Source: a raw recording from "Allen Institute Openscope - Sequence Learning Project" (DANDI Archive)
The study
Head-fixed mice on a running wheel passively watch three 2 s greyscale natural movie clips (A, B, C) while two-photon microscopy images four visual cortical areas at two depths each, in random-order sessions before and after training on the fixed sequence A-B-C.

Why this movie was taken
It is one of many recordings, not chosen for what it shows, so it may be uneventful. Awake male mouse 703100 (133 days, Cux2-CreERT2;Camk2a-tTA;Ai93), no earlier training on record, 21 min into a random-order session. Area LM, 175 µm deep; GCaMP6f in upper-layer excitatory neurons brightens when a cell fires. Left: fluorescence, fixed contrast. Right: same field as dF/F against each pixel's clip median, 0% black to +56% white; steadily bright cells can look dark there. Flickering speckle is noise. Pixels 1.21 µm; 142 frames, 0 to 59.26 s, about 0.42 s apart, each averaging 4 raw frames, so fast changes are blurred. Motion-corrected by the authors, cropped, shrunk and smoothed. Stimuli change every 2 s from 0.8 s; grey screen at -1.2, 2.8 and 30.8 s, otherwise clips. Mean running speed per 3 s: 21 to 42 cm/s.

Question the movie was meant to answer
Which cells, if any, change in brightness, when, and is there any relation to the clips, grey screen or running?

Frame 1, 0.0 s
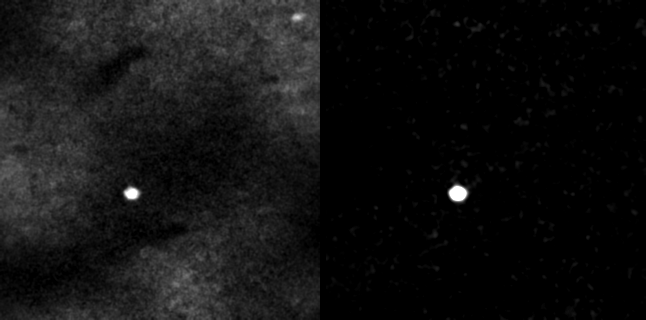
This is layer 2/3 of LM, a higher visual area that in mice receives input from V1, imaged through its Cux2-lineage excitatory neurons. When such a neuron fires, calcium enters through voltage-gated channels, binds GCaMP6f and brightens the soma. The signal decays over hundreds of milliseconds and reports bursts far better than single spikes; in this mouse line, wide-field imaging caught only about one in six single-spike events (PMC8060029). Upper-layer neurons typically fire sparsely, driven by feedforward visual input and recurrent partners, with gain modulated by running and arousal. The recording asks which cells respond to the clips, the grey screen or locomotion in a mouse with no earlier training on record.

At this moment the screen is grey and the mouse is running. One neuron is strongly active: its compact soma saturates both panels, far above its own clip median, so it has probably just fired a burst. With no clip showing, the cause could be the grey screen, a preceding clip, running-related drive or spontaneous activity; one frame cannot decide. A second small bright body near the field's edge shows no dF/F because it is well below its own clip median, so it is probably less active than usual. The diffuse, probably neuropil, fluorescence is also about 3% below its median, which fits little visual drive on grey. The dark elongated bands are probably blood vessels or their shadows.

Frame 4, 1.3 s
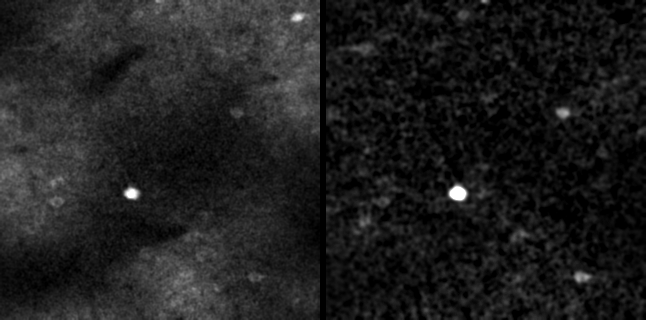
The local network becomes more active around the onset of the first clip at 0.8 s. The neuropil brightens slightly across most of the field, and several previously silent neurons rise modestly. One toward the field's far side comes up at about 0.8 s and strengthens, and another lower down joins by 1.3 s. A few on the opposite side show faint rings, as expected when GCaMP6f fills the cytoplasm but not the nucleus. The timing fits feedforward visual drive, but a single onset cannot exclude running, arousal or slight focal shift.

A branched process with bright spots, probably dendrite or axon, flares at 0.8 s and is gone by 1.3 s. Its first hint at 0.4 s precedes the clip, so the clip probably did not start it.

The brightest neuron stays saturated throughout. GCaMP6f from one brief burst should be fading, so it probably keeps firing, though saturation could hide a partial decline. Its activity began before the clip.

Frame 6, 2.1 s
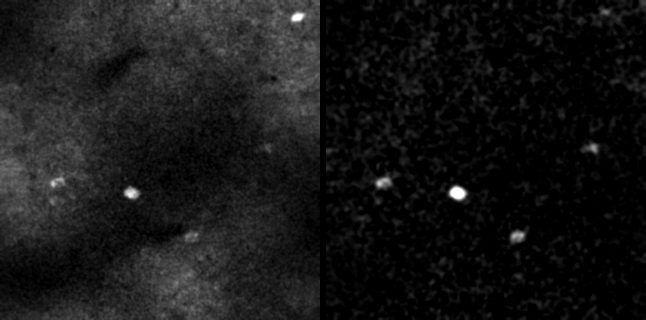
Activity in LM passes to a different set of neurons while the same clip is still playing. The two neurons that rose near clip onset switch off first: the lower one is back at baseline by 1.7 s, and the far-side one fades over the same interval and is gone by 2.1 s, a loss fast enough to fit GCaMP6f clearance after a short burst. Meanwhile, a neuron below the brightest cell strengthens from a faint 1.3 s signal, another on the far side appears at 1.7 s and is already weakening, and one of the two ring-shaped cells opposite brightens as its neighbour fades. This turnover is what neurons tuned to passing movie features would produce, but only repeats of the clip could separate that from spontaneous firing.

Neuropil subsides with the clip still on, perhaps as an onset response or arousal wanes. The brightest neuron now dims in raw fluorescence though its dF/F stays saturated, so its firing has probably slowed.

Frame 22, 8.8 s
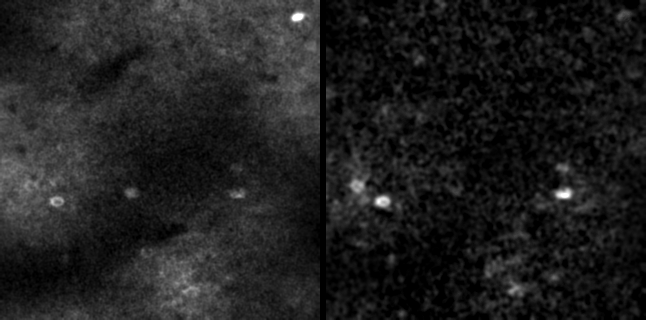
The local network falls nearly silent on the grey screen and re-engages as soon as clips return. From 3.4 to 4.6 s the neuropil is more than 2% below its clip median and, apart from the central neuron, almost every soma is quiet. By 5.0 s, 0.2 s into clip C, neuropil has jumped by about 5% and two neurons, one low in the field and one near the steadily bright edge body, are strongly active. The mouse kept running, so this favours visual drive over locomotion, although one grey period cannot exclude an arousal dip.

Participation then keeps rotating, and clip C is shown twice in a row. A patch on the ring-cell side brightens 0.7 to 0.8 s into both showings (5.5 and 7.6 s), and a soma at that side's border about 1.1 s into both, more weakly the second time. This is a first hint that cells are locked to moments in the clip. By 8.8 s one of the paired ring-shaped cells, the one that had dimmed by 2.1 s, is strongly active along with a far-side neuron and a cell farther toward the ring side, after neuropil has risen again late in the clip.

The initially brightest neuron declines over about 8 s, with a small rebound at 4.6 s, late in the grey period. That is too slow for clearance after one burst, so its firing probably tapered, with no visible boost from clip onset.

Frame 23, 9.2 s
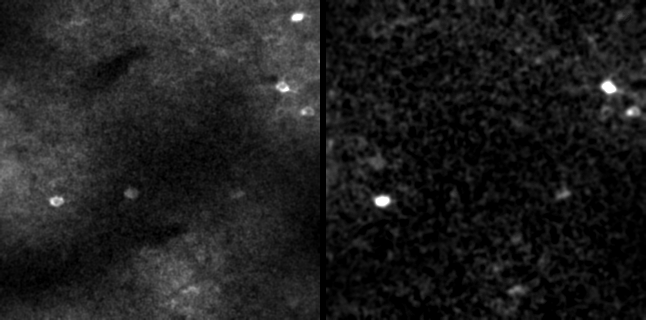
A new group of neurons joins within about 0.4 s of the change from clip C to clip B at 8.8 s. Near the field's edge, one soma goes from undetectable to saturated dF/F, its neighbour rises partway, and a third cell beside them shows a faint ring. Visual drive reaches mouse cortex within about 100 ms (74 ms in V1 and 91 ms in other higher areas for movie frames, PMC10619982), and GCaMP6f rises quickly after a burst, so this timing fits a response to the new clip's opening images. Coincidental or shared recurrent activity remains possible. Neuropil adds nothing at this step, but only because it had already climbed by about 4% between 8.0 and 8.8 s, before the change, and stays near its highest level. Axonal and dendritic input is therefore strong here, and a general rise in drive cannot be ruled out.

The active ring-shaped cell strengthens across the boundary, but it was already bright at 8.8 s, so the new clip probably did not start its firing. The cell farther toward the ring side switches off and the far-side neuron drops by more than half, as expected if they stopped firing and GCaMP6f is clearing. The ring cell's close partner stays quiet throughout.

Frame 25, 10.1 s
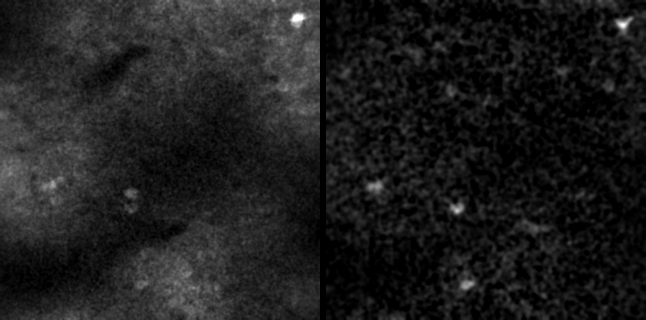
The neurons recruited near the clip change fall silent while clip B continues, so they signalled its opening rather than its whole duration, if the clip drove them. The edge neuron drops from saturated to moderate dF/F by 9.7 s and to a trace by 10.1 s, and its neighbour fades even faster. Such rapid loss fits a brief burst followed by GCaMP6f clearance.

The strongly active ring-shaped cell also collapses by 9.7 s, whereas its partner starts to recover then and is clearer at 10.1 s. This exchange, resembling the one near 2.1 s, could reflect different feature preferences or competition through unlabelled inhibitory interneurons; these frames cannot separate them.

By 10.1 s, 1.3 s into the clip, a different ring-shaped neuron appears directly beside a steadily visible one, and another becomes active lower in the field. Neuropil dips by about 2% at 9.7 s and regains most of it at 10.1 s together with these cells, so the new images probably bring a second wave of input rather than recruiting somata alone. The new dF/F crescent beside the steadily bright edge body may be an overlapping neighbour or slight residual motion.

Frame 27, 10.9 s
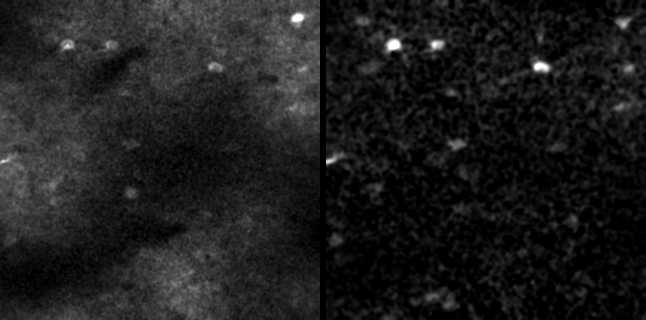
Around the change from clip B to clip A at 10.8 s, LM recruits another distinct set of neurons. Two neighbouring somata near the vessel-like band and a third farther along go from no detectable signal at 10.5 s to strong dF/F at 10.9 s, the first and third saturating. At least two show the ring or crescent expected of a nucleus-excluding cytoplasm. A thin process at the field's edge flares too, probably dendrite or axon of a cell outside the plane. Rises this abrupt suggest bursts. Some may answer the new clip's opening images, but at only 0.1 s after the change others may still be reporting the last images of clip B, since visual latency and GCaMP6f rise add delay.

Neuropil rises by about 1%, so input grows modestly while the strong signals stay cell-specific. Late in clip B, activity was still rotating: the lower neuron gave way to another nearby at 10.5 s, and an edge-side ring cell appeared. Both fade by 10.9 s, as does the ring cell beside the steadily visible one, which stays bright.

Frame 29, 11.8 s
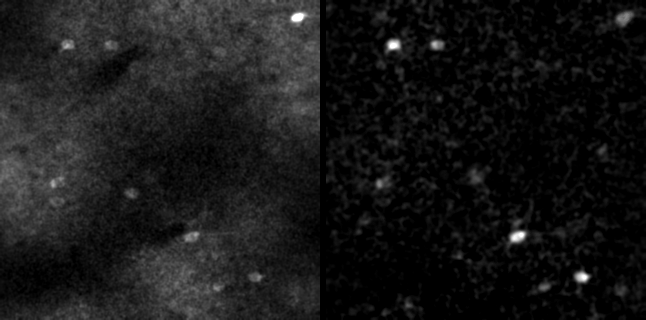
LM replays part of its earlier response as clip A is shown a second time. The lower neuron that fired 0.5 s into A at 1.3 s saturates again 0.5 s into it at 11.3 s, then declines slightly. The neuron beside the lower vessel-like band, active about 1 s into A at 1.7 to 2.1 s, is moderate at 11.3 s and saturated by 11.8 s, again about 1 s in; a thin process leading from it is probably a dendrite filling with calcium. One paired ring cell also brightens near 1 s both times. The same cells in the same order, 10 s apart, favour locking to successive movie features over spontaneous firing, though this is only one repeat.

Other cells recruited around the change diverge. The farther one fades by 11.3 s and is gone by 11.8 s. The neighbouring pair near the upper vessel-like band alternates: one drops sharply at 11.3 s as its partner saturates, then rebounds as the partner weakens. The rebound implies renewed firing. Opposite changes in adjacent somata argue against a shared focus shift or arousal, and could reflect different feature preferences or local inhibition. Neuropil falls by about 2% over the interval, so the new bursts are not part of a general surge.

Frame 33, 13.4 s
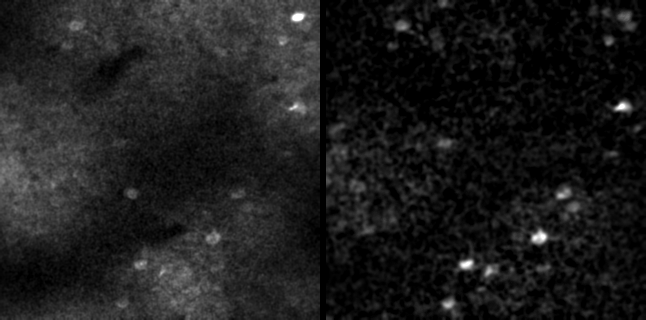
LM goes through a lull late in clip A, then recruits a larger, more spread-out group after clip C begins at 12.8 s. By 12.2 s the lower neurons are fading, and by 12.6 s the cell beside the lower vessel-like band has gone, as expected when bursts end and GCaMP6f clears. The pair near the upper vessel-like band swaps again: at 12.6 s the partner re-saturates as the other dims, so both cells fire more than once during this clip. Both are nearly silent by 13.4 s.

At 13.0 s a small far-side body and a low neuron saturate, and by 13.4 s several lower neurons and an edge cell with a short process have joined. The low neuron and the cell near the steadily bright edge body are the same two that were first to fire when clip C opened at 4.8 s, which supports tuning to C's first images. The link is not clean: the cell near the edge body already saturates at 12.6 s, before the change, and the low neuron is faintly visible then. Neuropil climbs by about 4% from 12.2 to 13.4 s, so axonal and dendritic input rises across the field as this group is recruited, probably feedforward drive spreading through recurrent partners.

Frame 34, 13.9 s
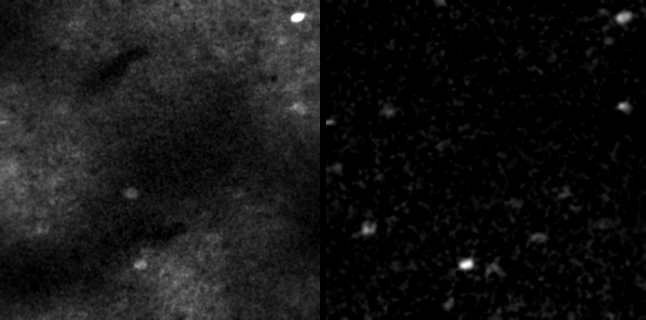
Most of the group recruited by clip C falls silent together about 1.1 s into it, and neuropil drops by more than 3% with them, so the whole field loses drive at once. The saturated neuron beside the lower vessel-like band drops to a faint crescent, while the pair above it and the low neuron nearly disappear, as expected if brief bursts ended and GCaMP6f is clearing. The edge cell weakens and its short process is lost.

One lower neuron remains saturated, so it probably keeps firing. On the ring-cell side, a patch barely detectable at 13.4 s is now moderately active. It is the one that brightened 0.7 to 0.8 s into clip C at 5.5 and 7.6 s, so it has now followed all three showings of C, a little later this time.

The shared fall fits waning feedforward and recurrent drive as the clip's content changes; an arousal change could add to it. A shift of the imaging plane is less likely, because the surrounding cells and vessels keep their appearance. The steadily bright edge body rises in dF/F while the others fall, so it follows its own time course.

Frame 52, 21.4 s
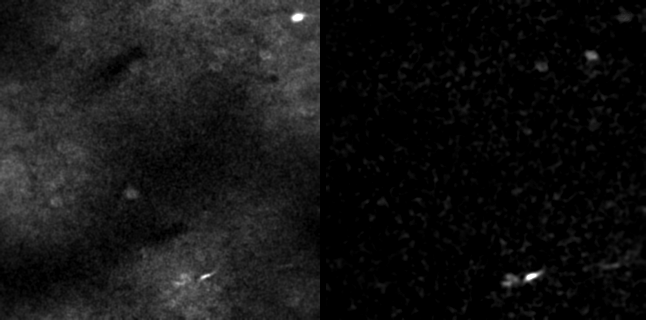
LM becomes sparse as clips continue, yet several of its few events keep to clip time. The lower neuron that outlasted its group has almost stopped by 14.7 s and fires again at 15.1 s, 0.3 s into the next showing of C, so this is a second burst and not a taper. A pyramidal-shaped soma and a small round body are active late in that clip, at 16.4 s. A cell below the central dark region saturates at 16.8 s, as the third C begins, with a thin process beside it, and fades by 17.7 s.

From 17.7 to 20.2 s only one soma at a time stands out, at 18.5, 19.3 and 19.8 s. Neuropil nevertheless rises by more than 2% from 18.1 s into clip B, whereas on grey it stayed low, so visual input probably persists with few cells passing threshold. Lower gain or arousal could explain the sparseness.

At 21.0 s the farther neuron and edge process that flared at 10.9 s flare again. Both events fall 2.1 to 2.2 s after clip B began, so they probably report B's last images rather than the next clip's first ones. At 21.4 s a tapering process, probably dendrite, saturates beside a weaker cell, with moderate far-side activity. The steadily bright edge body dims at 17.7 to 18.9 s and recovers by 20.2 s, unrelated to any clip change.

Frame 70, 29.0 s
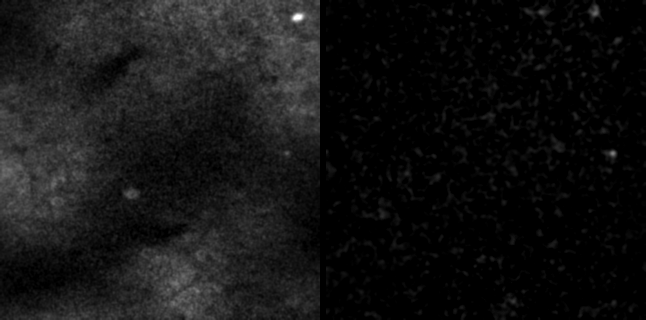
LM replays a set of neurons that had fired earlier in clip B. In the B that began at 20.8 s, a lower neuron is active at 21.9 s; at 22.3 s the neighbour beside the central steady neuron saturates with a signal beside the edge body and a low neuron, and by 22.7 s an edge ring cell, the farther neuron and the edge process join. The same cells fired in the same order from 10.1 to 10.9 s, at matching times in the earlier B. Chance co-activity is therefore unlikely; this looks like a sequence set by the movie, reaching many cells late in the clip because that is when its images suit them. Neuropil peaks modestly at 22.3 s, in step with them.

The response then thins, but its timing holds. The lower neuron fires again at 24.0 and 26.1 s, each time about 1.2 s into another B, while the neighbour of the central neuron stays silent, so some cells answer only part of the showings. When clip A returns at 26.8 s, the neuron beside the lower vessel-like band is active at 27.7 and 28.2 s, about 1 s in, as in both earlier showings of A. A ring-shaped cell is active at 24.4 s.

The steadily bright edge body rises by 22.3 s and declines after 24.4 s. At 29.0 s, 0.2 s into the next B, only a small far-side body stands out, before the time at which B's cells usually fire.

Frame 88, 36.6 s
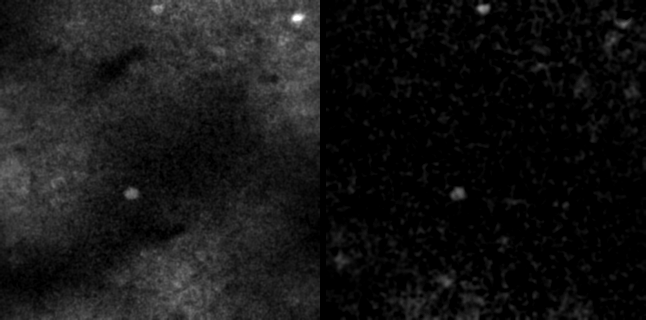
The central, steadily visible neuron fires a very strong burst that begins on the grey screen. It is at baseline at 31.9 s but clearly brighter at 32.4 s, before the grey ends at 32.8 s, so the returning clip did not start it. Late-grey drive or spontaneous firing are the remaining readings. By 32.8 s its soma saturates and several dendrites light up, one branching, as expected if action potentials back-propagate and open dendritic calcium channels. The dendrites fade within about a second, while the soma dims through 36.6 s. Thin processes clear calcium faster because of their high surface-to-volume ratio; the slow somatic tail probably reflects a large calcium load, further firing, or both.

Other cells keep to clip B. The lower neuron that answers it fires 1.0 to 1.3 s into three showings, at 29.8, 34.0 and 36.1 s, and is not active late in the grey. The farther neuron that reports B's last images is active at 30.7 and 31.1 s although grey follows, so it does not need a next clip. A ring-side neuron at 30.3 s and upper-edge somata at 31.9, 32.8 and 36.6 s are isolated events.

Neuropil stays 1 to 2% below its median through most of the grey and rises to 1.4% above it after B returns, as it did during the preceding B. This supports loss of visual drive on grey.

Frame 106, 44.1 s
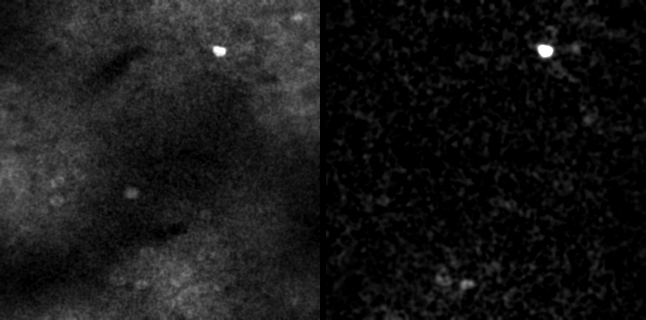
LM continues its clip-specific sequences while one neuron near the upper vessel-like band fires two separate bursts. It is undetectable at 41.6 s, moderate at 42.0 s and saturated at 42.4 s, fades almost to its weak starting level by 43.7 s, then saturates again at 44.1 s. The bursts start 1.2 to 1.3 s into two successive showings of clip B, so they fit the same images, but earlier B clips barely engaged it, so a temporary rise in its excitability is probably also involved.

The clip A sequence recurs in order after 38.8 s: the lower neuron at 39.1 to 39.5 s, then the neuron beside the lower vessel-like band at 39.9 s, 1.1 s in. The lower neuron tied to clip B is active at 42.0 s and again at 43.7 to 44.1 s, about 1.2 s into each B. During clip C at 36.8 s, a lower ring-shaped cell is strongly active at 37.4 s, and a ring-shaped neuron on the ring-cell side saturates at 38.2 s and fades over a second.

The central neuron's dF/F is nearly at baseline by 37.8 s. The steadily bright edge body dims from 36.6 s to less than half its usual display level by 41.6 s and stays low through 44.1 s. Cells and vessels around it keep their appearance, which favours a real calcium decline over axial drift. A far-side neuron and an upper-edge soma fire repeatedly at differing clip phases.

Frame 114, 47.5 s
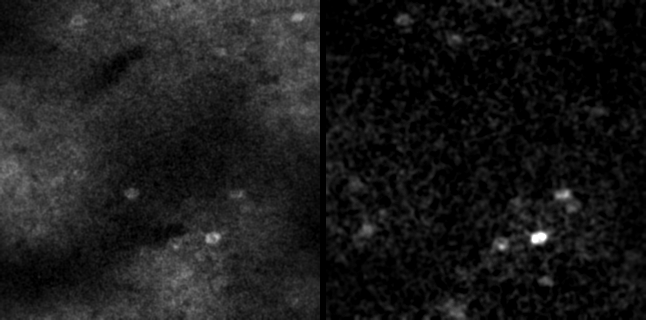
Clip C recruits its own group after 46.8 s, as the neuron near the upper vessel-like band winds down. That neuron stays saturated or nearly so through 45.0 s, dims by 45.4 s and fades to a weak signal by 47.1 s with small rebounds at 45.8 and 46.7 s, so clearance of a large calcium load is probably mixed with some residual firing. During clip A, the cell beside the lower vessel-like band again peaks 1 s in, at 45.8 s, as in every earlier A.

A neuron near the upper edge saturates with processes lit at 46.7 s, just before the change to C, so the new clip did not start it; it has collapsed by 47.5 s, as expected of a strong but brief burst. By 47.1 s a low neuron is active and a lower neuron near the vessel-like band is faint; by 47.5 s the latter saturates, joined by a ring-shaped neighbour, two adjacent somata and the ring-side patch. The low neuron, the saturating neuron and the adjacent pair fired in this order after C began at 12.8 s, so the clip's opening images probably drive them, and neuropil rises with them.

The steadily bright edge body remains far below its median at 47.1 s, as it has for several seconds, and rises only slightly by 47.5 s.

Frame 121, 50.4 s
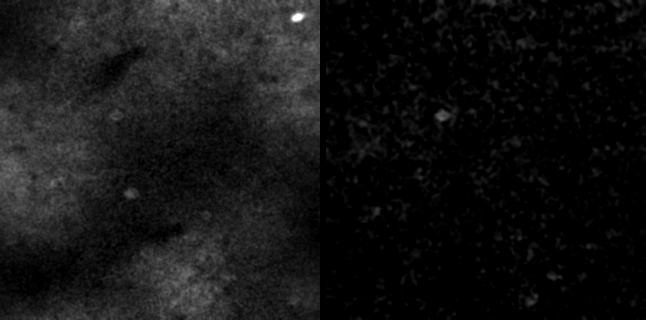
The clip C group falls silent while the clip continues, and clip A then recruits its usual sequence. The saturated neuron is much weaker at 47.9 s and a trace by 48.3 s, and its companions fade too, as expected when short bursts end and GCaMP6f clears. Few somata are active around the change to A at 48.8 s.

By 49.2 s, 0.4 s into A, the lower neuron tied to this clip and an upper-edge soma are already strongly active, and a paired ring cell brightens. The upper-edge soma is gone by 49.6 s while the lower neuron persists and then fades as its neighbour activates at 50.0 s. The cell beside the lower vessel-like band strengthens to saturation at 50.0 s, 1.2 s in, and is gone by 50.4 s, leaving one moderate ring-shaped neuron. This cell has now fired about 1 s into all six showings of A and has not answered B or C, so selectivity for a moment in clip A is well supported.

The steadily bright edge body climbs back over about 2 s, from 47.5 to 49.6 s, reaching its usual level without regard to the clip change. Such slow recovery with unchanged surroundings fits renewed firing better than an axial shift.

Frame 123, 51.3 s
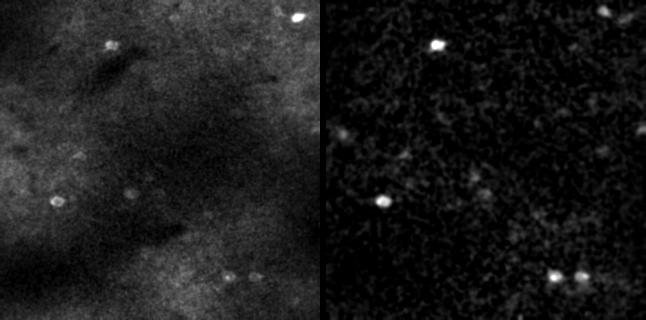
LM comes back out of a quiet spell as clip A is shown again at 50.8 s, recruiting several scattered neurons within about 0.5 s. A soma beside the upper vessel-like band is faintly active at 50.9 s and saturates dF/F by 51.3 s; it also rose at the start of the A at 10.8 s. One of the paired ring cells, with the dark nucleus expected of healthy GCaMP6f cells, goes from a barely visible outline to strong dF/F over the same step. Lower in the field the neuron tied to clip A comes up 0.5 s in, at its usual time, together with its neighbour. A faint cell beside the central steady neuron joins, as it has at this phase of most A showings. Weaker responses appear beside the steadily bright edge body and at both lateral edges.

Neuropil rises from about 1% below its median to nearly 2% above it, so shared input from axons and dendrites increased. With familiar cells returning at familiar times, clip-driven feedforward drive is the better explanation, although arousal may set how many cells join.

The moderate ring-shaped neuron left at 50.4 s persists across the boundary, then disappears by 51.3 s, as expected once firing stops. The edge body itself stays near its usual level.

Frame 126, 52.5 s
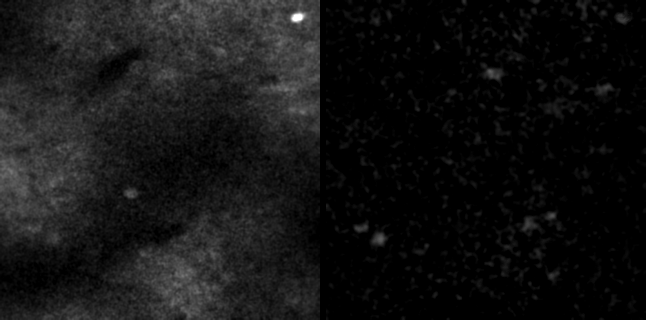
The neurons recruited around the start of clip A fall silent within about a second, and by 52.5 s LM is nearly quiet while the clip still plays and the mouse keeps running. The soma beside the upper vessel-like band steps down from saturation to a trace by 52.1 s, and the ring-side neuron is already much weaker at 51.7 s and then gone, as expected when GCaMP6f clears after short bursts. The two adjacent lower somata separate: one fades by 51.7 s, while its neighbour stays active to 52.1 s, probably with a few more spikes. The cell beside the lower vessel-like band answers this A only weakly, near 51.7 s, so its timing holds while its strength varies from showing to showing.

Late recruits are brief. A bottom-edge cell appears only at 51.7 s, and one below the central dark region peaks at 52.1 s, so turnover continues before the lull. A far-side horizontally streaked signal at 52.1 s could be a process or partly tissue movement.

Neuropil dF/F also falls by nearly 2% to 52.5 s, so input from axons and dendrites wanes too, as it does late in other showings of A. Clip content is therefore the likeliest cause, with arousal a possible contributor; running alone evidently does not sustain activity.

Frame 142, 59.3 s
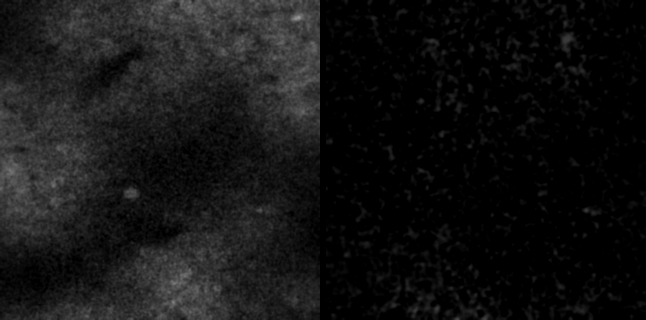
Clip A is shown twice more and recruits LM each time, before clips C and B bring fewer cells. By 53.4 to 53.8 s scattered somata are active, and by 54.6 s mostly different ones have taken over, led by a ring-shaped neuron that stays saturated to 55.5 s. A nearby neuron saturates at 55.9 s with several processes lit, as expected if spikes back-propagate into dendrites, yet is weak by 57.2 s, so its intense firing has stopped.

The cell beside the lower vessel-like band is active at 53.8 s, nearly off by 54.6 s and active again at 55.9 s, about 1 s into both showings of A. It is absent at 58.0 s, 1.2 s into clip C. It has now answered every A and no other clip, so selectivity is clear. The ring-shaped neuron saturates again at 58.4 s, 1.6 s into C, close to the phase at which it fired in the C at 36.8 s, and a cell below the central dark region is active at 58.8 s.

The steadily bright edge body dims from 55.9 s while cells around it keep their appearance, favouring reduced firing over axial shift. At 59.3 s, 0.5 s into clip B, almost no somata respond. That is typical of B, whose cells usually fire about 1 s or more into the clip, so this silence is not a missed response.

